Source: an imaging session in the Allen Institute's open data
# Motor cortex neurons follow a moving water spout and are quiet for the drink

In this session one neuron in a mouse's motor cortex controlled a water spout, and the mouse was in no hurry to drink. The neuron brought the spout within reach on the first four trials, and the mouse never licked. Later it often left the spout standing at its mouth for many seconds, once for a full minute.

That delay separates events that normally fall together: the neuron's burst, the spout's arrival, the first lick and the water. Seen apart, they show a small group of superficial neurons whose activity goes with the movements of the spout. The cells respond when it is pulled away, stay active while it returns, and are quiet when the mouse finally drinks. One responds when the spout moves close to the mouth, in either direction. Rewards became more frequent over the first 40 trials, yet the controlling neuron's response showed no matching growth.

## The circuit and the task

The cells are excitatory neurons about 125 µm below the surface of the left primary motor cortex, in upper layer 2/3, of a female mouse four and a half months old. They carry the calcium indicator GCaMP6m and were imaged about 19 times a second for 14 minutes. Activity is given as ΔF/F, the rise in fluorescence as a percentage of a cell's resting level. The experimenter picked 14 cells. One, the conditioned neuron, drove the spout. The other 13 are called its neighbours here, though their distances from it are unknown.

Each trial began with the spout withdrawing, followed 0.4 s later by a tone. Whenever the conditioned neuron exceeded about 45% ΔF/F, the spout advanced in steps of 0.55 mm, faster for stronger activity. Eleven steps within 10 s counted as arrival, and a lick then released water. After two more steps the spout met its limit and stayed parked, whatever the neuron did. After a reward, the next trial waited until the neuron was below threshold. The threshold never changed over the 59 complete trials. Licks are known only from contacts with the spout, which on 12 trials began before it had arrived.

Other work supplies two pieces of background. In the published version of this task, mice increase the conditioned neuron's activity within tens of trials while most surrounding cells change little, and a pole on the spout lets them follow its position with their whiskers (Daie and colleagues, 2026, bioRxiv preprint). Motor cortex also receives touch signals. Deflecting a whisker activates a patch about 1.5 mm in front of the skull landmark bregma and 1.3 mm to the side, while the tongue and jaw region lies about a millimetre further out (Mayrhofer and colleagues, 2019, Neuron). The listed position of this recording, 1.5 mm forward and 1.5 mm to the side, would fall in the whisker patch. That position is only nominal, however, and the records do not say whether a pole was fitted.

## 1. The conditioned neuron suited the task from the start

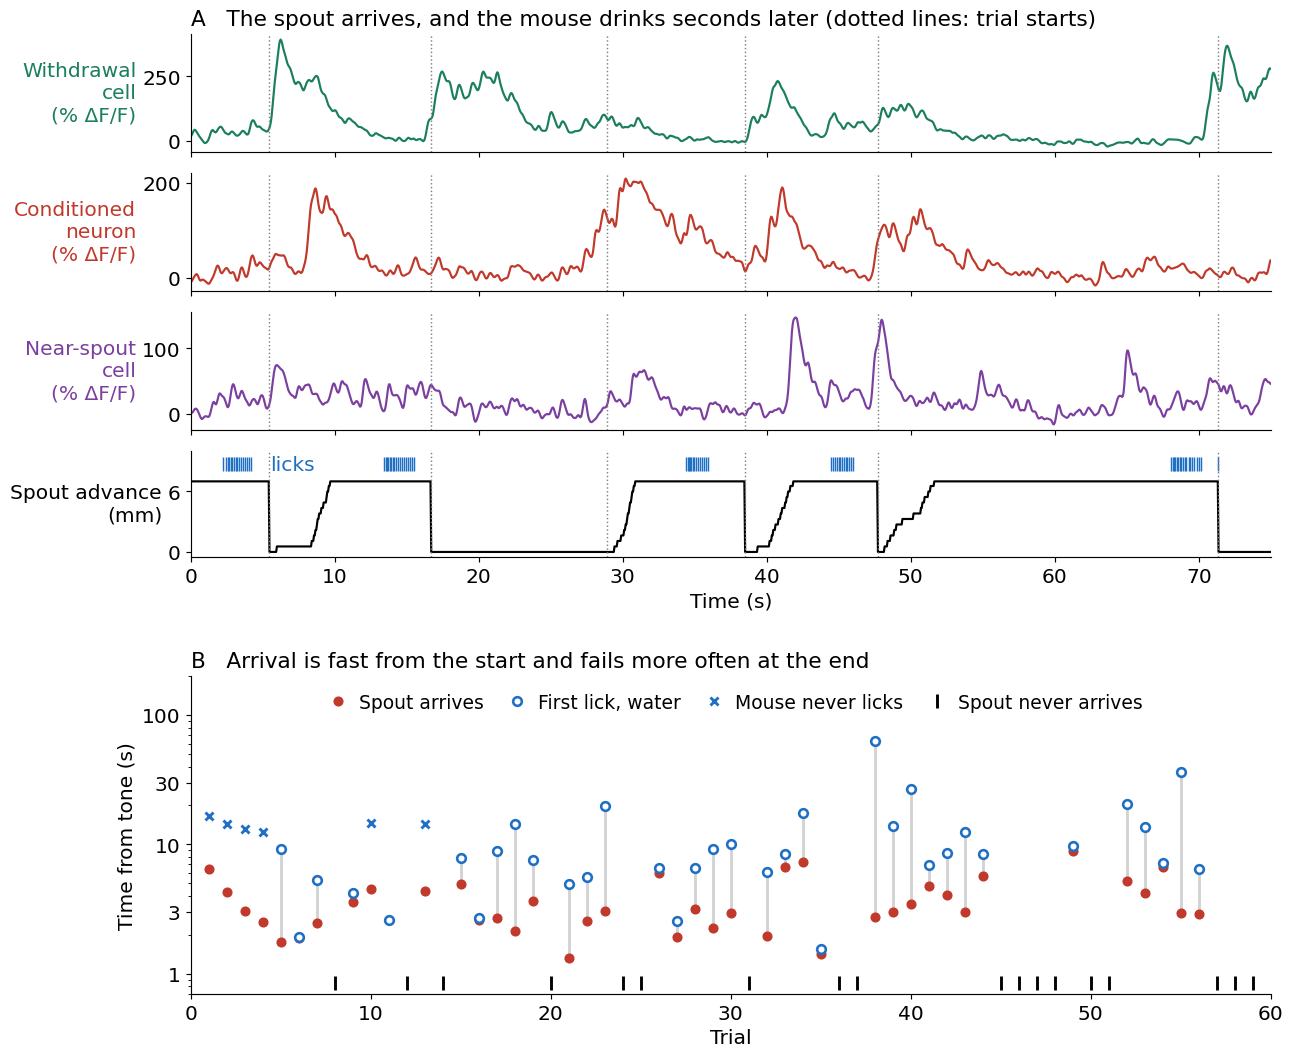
The conditioned neuron fired in bursts that typically peaked near 130% ΔF/F and lasted 2.5 s at half height (panel A). It delivered the spout on 41 of 59 trials, in a median of 3.1 s. Its bursts were timed to the trials. Replayed from the true trial starts, its activity would deliver the spout within 5 s on 31 trials. Replayed from arbitrary starting points, it would do so on about 13 (95% range 8 to 18).

The mouse was much slower than its neuron (panel B). After 31 of the 41 arrivals it did not lick for at least 2 s, and after six of these it never licked. On the 35 rewarded trials the median wait was 3.7 s.

Rewards rose from 40% of the first ten trials to 75% of trials 21 to 40, which looks like learning. But the spout arrived on 90% of the first set and 75% of the second. What improved was collection, helped by a change at trial 15 that extended the time allowed for licking from 10 s to 100 s. Only half of trials 21 to 40 met the old limit. The neuron's mean activity in the 4 s after the tone was 71%, 79% and 73% in three successive blocks covering the first 44 trials, with no trend.

The neuron probably already received input that suited the task. Arrival did speed up over the first four trials, from 6.4 s to 2.5 s, but the mouse had not yet drunk anything in this recording. Earlier training could have shaped the response, since the animal's history is not given. The published study deliberately chose neurons with weak responses at trial start, and this neuron may simply have had little left to learn.

## 2. The departing spout sets the cells off before the tone

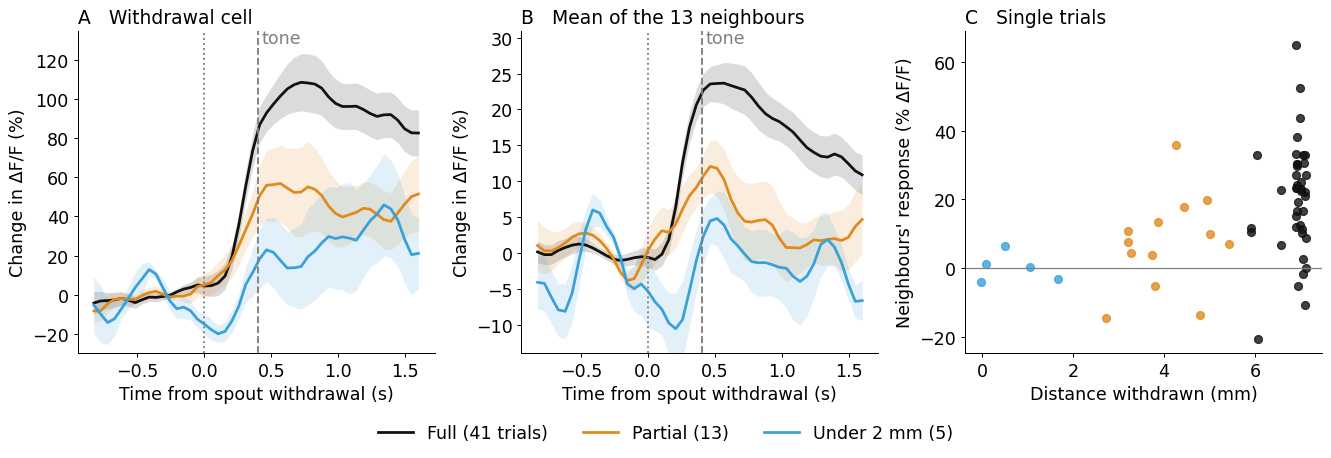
Eleven of the 14 cells brightened at the start of a trial (each p < 0.01 against shifted timings), and none dimmed. The rise began about 0.2 s after the spout started to withdraw and was almost complete, on average, when the tone sounded. The strongest responder, called the withdrawal cell here, gained about 100% ΔF/F within 0.8 s of a full withdrawal and stayed active for several seconds. (Shading and error bars in the figures show standard errors.)

Failed trials leave the spout with less distance to travel back while the tone stays the same, though they may also leave the mouse in a different state. The neighbours' mean response was 20% after 41 full withdrawals of 6 to 7 mm, and 8% after 13 partial ones. It averaged zero on the five trials with less than 2 mm of withdrawal, although so few trials cannot exclude a small response to the tone. Full withdrawals still gave larger responses after allowing for time in the session (p = 0.004). The withdrawal cell's own grading (panel A) is less secure: nine partial withdrawals fell in a late slump, and the four earlier ones drove it as strongly as full ones. Recent water was not required: the six full withdrawals of an untouched spout, all early in the session, raised the neighbours by 37%.

Some of this widespread signal may be light from surrounding axons and dendrites. Five cells kept a clear response once the signal common to the field was removed. They included the withdrawal cell and the conditioned neuron, and together they still responded about four times as strongly to full withdrawals as to shorter ones.

The likely trigger is the feel or sound of the retreating spout, or a quick movement that the mouse makes in reply. A larger response in the neighbours went with a faster return of the spout (rank correlation with travel time −0.35, or −0.27 allowing for time in the session, p = 0.04), so it may reflect how strongly each trial engages the animal.

Two results limit a purely sensory reading. The conditioned neuron's slower build-up was not reliably smaller after short withdrawals, and it delivered the spout on three of the five trials with almost none. Also, several cells began to rise after a drink, before the spout had moved. Withdrawal followed 31 of the 35 rewards by about 3.2 s, so this could be anticipation, or a shift of posture as licking ends.

## 3. One cell signals that the spout is coming close

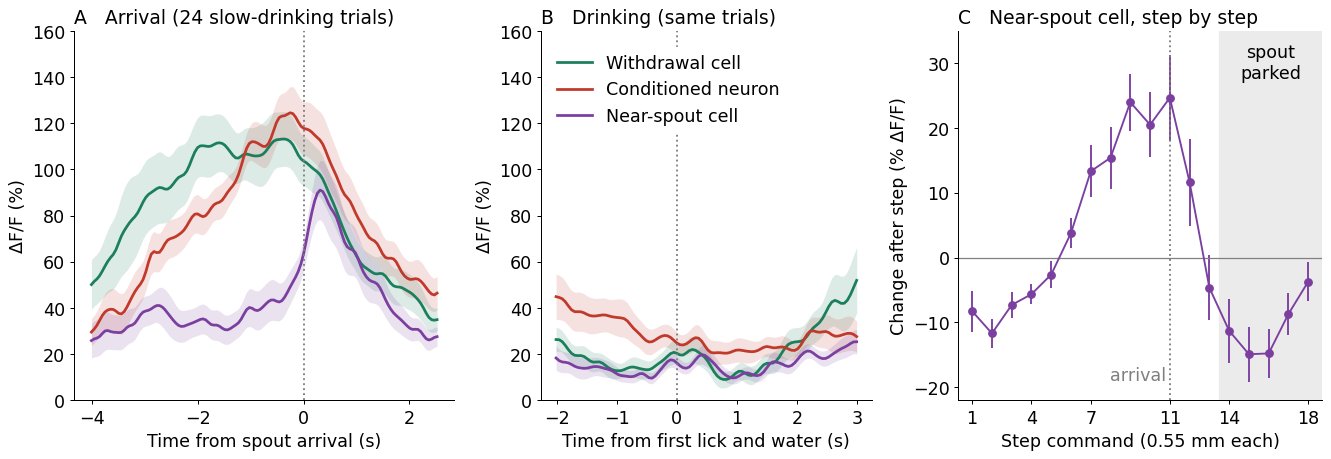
On average the cells became active in a sequence (panel A). The withdrawal cell rose first. The conditioned neuron built up more slowly and peaked 0.3 s before arrival, as expected, since its bursts cause arrival. A third cell, the near-spout cell, peaked 0.3 s after arrival.

This cell's response to a step depended on where the spout was (panel C). Its fluorescence fell by 8% around each of the first four steps, probably the tail of its earlier response. It began to rise once the spout had covered about 3.5 mm, and gained 22% around each of steps nine to eleven. When the spout was parked and further step commands moved nothing, the cell fell again. It also responded when the spout left the mouth, by 33% for a full withdrawal and only 4% for a withdrawal from further away.

Across all arrivals the cell rose by 31%, and it rose on 33 of the 41, by very variable amounts. It averaged under 10% on seven late arrivals that were announced by an added sound. It was not counting time from the tone, because exchanging arrival times between trials left a rise of only 2%. Nor did it need tongue contact or water. On 24 arrivals with no lick nearby and no added sound, it rose by 33%. Removing the common signal hardly changed the response. One other cell behaved similarly but more weakly, rising by 13%.

The simplest guess is that the near-spout cell receives touch input from whiskers that the apparatus brushes only at close range. It could instead accompany a movement that the mouse makes when something nears its face, even a lick that falls short. Either way, this cortex held a signal that the spout had come, often seconds before the tongue touched it.

## 4. The mouse drinks while these cells are quiet

On 24 trials the mouse waited more than 2.5 s after arrival before licking, so drinking can be seen apart from the approach (panel B above). It licked vigorously, about eight times a second, and a typical reward drew 14 licks. The cells barely responded. The conditioned neuron averaged 111% in the 1.5 s before arrival and 23% in the first 1.5 s of drinking. The neighbours went from 37% to 11%. Twelve of the 14 cells were reliably lower during drinking than before arrival, and all 14 were below their own session average. The first lick brought only a brief rise of about 5% in the neighbours.

This could be mistaken for suppression by reward, but the quiet came first. The neighbours were already at 11% in the second before the first lick, and no cell fell reliably further once water flowed. That was slightly below the 15% seen at the same delay on trials when the mouse went on waiting (p = 0.03). The conditioned neuron showed no such difference. Quiet was not a condition for licking, however. On the 11 trials when the mouse drank promptly, it began with the neighbours still at 48%.

Weak licking signals fit a site outside the tongue and jaw region, although 14 chosen cells could easily miss a population of licking neurons. One guess about the long delays is that the moving spout provokes whisking or fidgeting, and that a mouse which has not drunk at once tends to settle first. The delay may also matter for learning. If reinforcement strengthens recently active synapses, water that comes several seconds after the burst should be a poor teacher. This session cannot test that idea.

## 5. The conditioned neuron can burst without the withdrawal cell

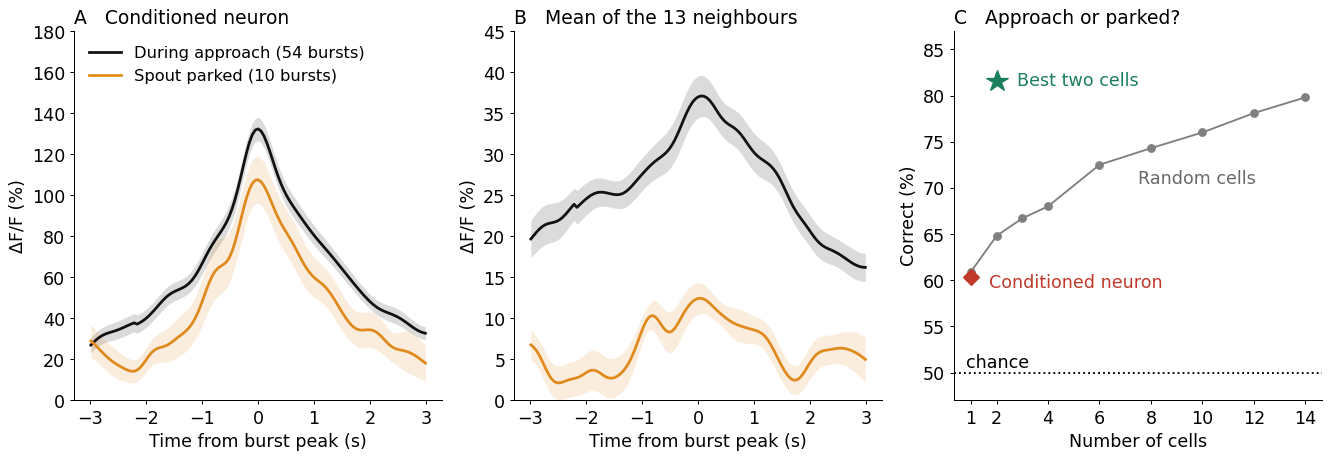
During the approach, the conditioned neuron looked like one member of a strongly active group. The long waits show that it can also burst against a quiet background. The neuron produced 54 bursts during approaches and ten more, on six trials, when the spout had been at the mouth for over 3 s. Those ten could move nothing, yet they were about four-fifths as large (panel A).

The withdrawal cell, which averaged 94% during approach bursts, averaged 9% during parked ones. For bursts matched in size, the neighbours as a whole averaged 32% and 10%. Most of that gap was already there 2 to 3 s earlier, however (panel B). Around the burst itself the neighbours rose in both periods, by about 12 points during an approach and 8 with the spout parked (p < 0.01 against random parked moments).

The conditioned neuron's mean correlation with its neighbours fell from 0.31 during approaches to 0.13 when parked. The weaker of the two arrival cells stayed well correlated in both periods, at 0.51 and 0.60. It may share an input with that neuron, or lie close enough to pick up its light.

A burst therefore neither needs nor sets off the group's strong trial activity, which probably comes from shared input. The small rise that accompanies bursts in both periods could be a weaker common drive or background light. Some coupling may also run through the apparatus itself: the neuron moves the spout, and the spout excites other cells. In a closed-loop experiment, two neurons can be correlated by way of the outside world.

## 6. Two neighbours report the state of the task better than the neuron that controls it

Half a second of activity from all 14 cells distinguished the approach period from the parked period with 80% accuracy on held-out trials, where chance is 50% (panel C above). Six random cells reached about 73%. The best pair reached 82%, and the same pair won whichever trials were held out. It consisted of the withdrawal cell and a second cell with sustained activity during the approach.

The conditioned neuron alone reached 60%, like the average single cell. Its mean activity was about twice as high during the approach as when parked, against four to five times for the best pair. Its low score partly reflects failed trials, which fill half of the approach time and by definition find it weak. On successful trials alone it reached 75%, still below the pair's 88%.

The distinction between a spout still to be fetched and one already delivered is thus concentrated in a few cells. They may follow the spout's absence or the animal's sustained effort. The conditioned neuron may combine some of that drive with another input that persists after the job is done.

## 7. The task response faded after ten minutes

The spout arrived on 35 of the first 44 trials but on only 6 of the last 15, a dividing line chosen after seeing the data. The conditioned neuron's rise from its pre-trial level fell from 50% to 15%, and the withdrawal cell's from 87% to 21%. The conditioned neuron mainly lost its timing, since it still spent 37% of the time above threshold, against 39% earlier. Failures shorten the next withdrawal, which could make a slump feed itself. That is not the whole explanation, because the withdrawal cell was also weak on the seven late trials that began with a full withdrawal (24% against 93% earlier).

Bleaching is unlikely, as the conditioned neuron's resting brightness stayed within about 4% of its earlier level. Three other cells did dim abruptly by 25 to 30% during trial 50, which suggests that the tissue shifted, but the slump had begun a minute before. Waning interest after 29 rewards is one guess, although the mouse touched the spout 16 times on each of two late failed trials. The rules also changed around this time, with a sound added at arrival in trials 41 to 53 and an automatic water setting switched on afterwards, so the cause cannot be isolated.

Two cells faded on a much earlier schedule. They averaged 67% and 60% in the 75 s before the first reward, and only 16% and 17% by minutes seven to ten. No other cell lost more than 14 points over that span. They might track early alertness or thirst, but both were among the three that later dimmed, and a slow drift out of focus would look similar.

## What this session adds

In this one mouse, superficial motor cortex neurons responded to the spout leaving, stayed active during its return and marked its final approach, while water evoked little. The conditioned neuron's trial-locked bursts delivered the spout on most trials with no measurable growth beyond the first few. The interface may have been reading out an existing reaction to the apparatus.

The main uncertainty is what that reaction consists of. No record of whisker, limb or brain movement was available, so touch, movement and arousal cannot be told apart. Image motion is an unlikely source of the large responses, which rose quickly, decayed over seconds and came at different times in different cells. It could contribute to the small shared ones. The cells were also chosen by hand, so the fractions given here describe this group and should not be read as a census of the layer.

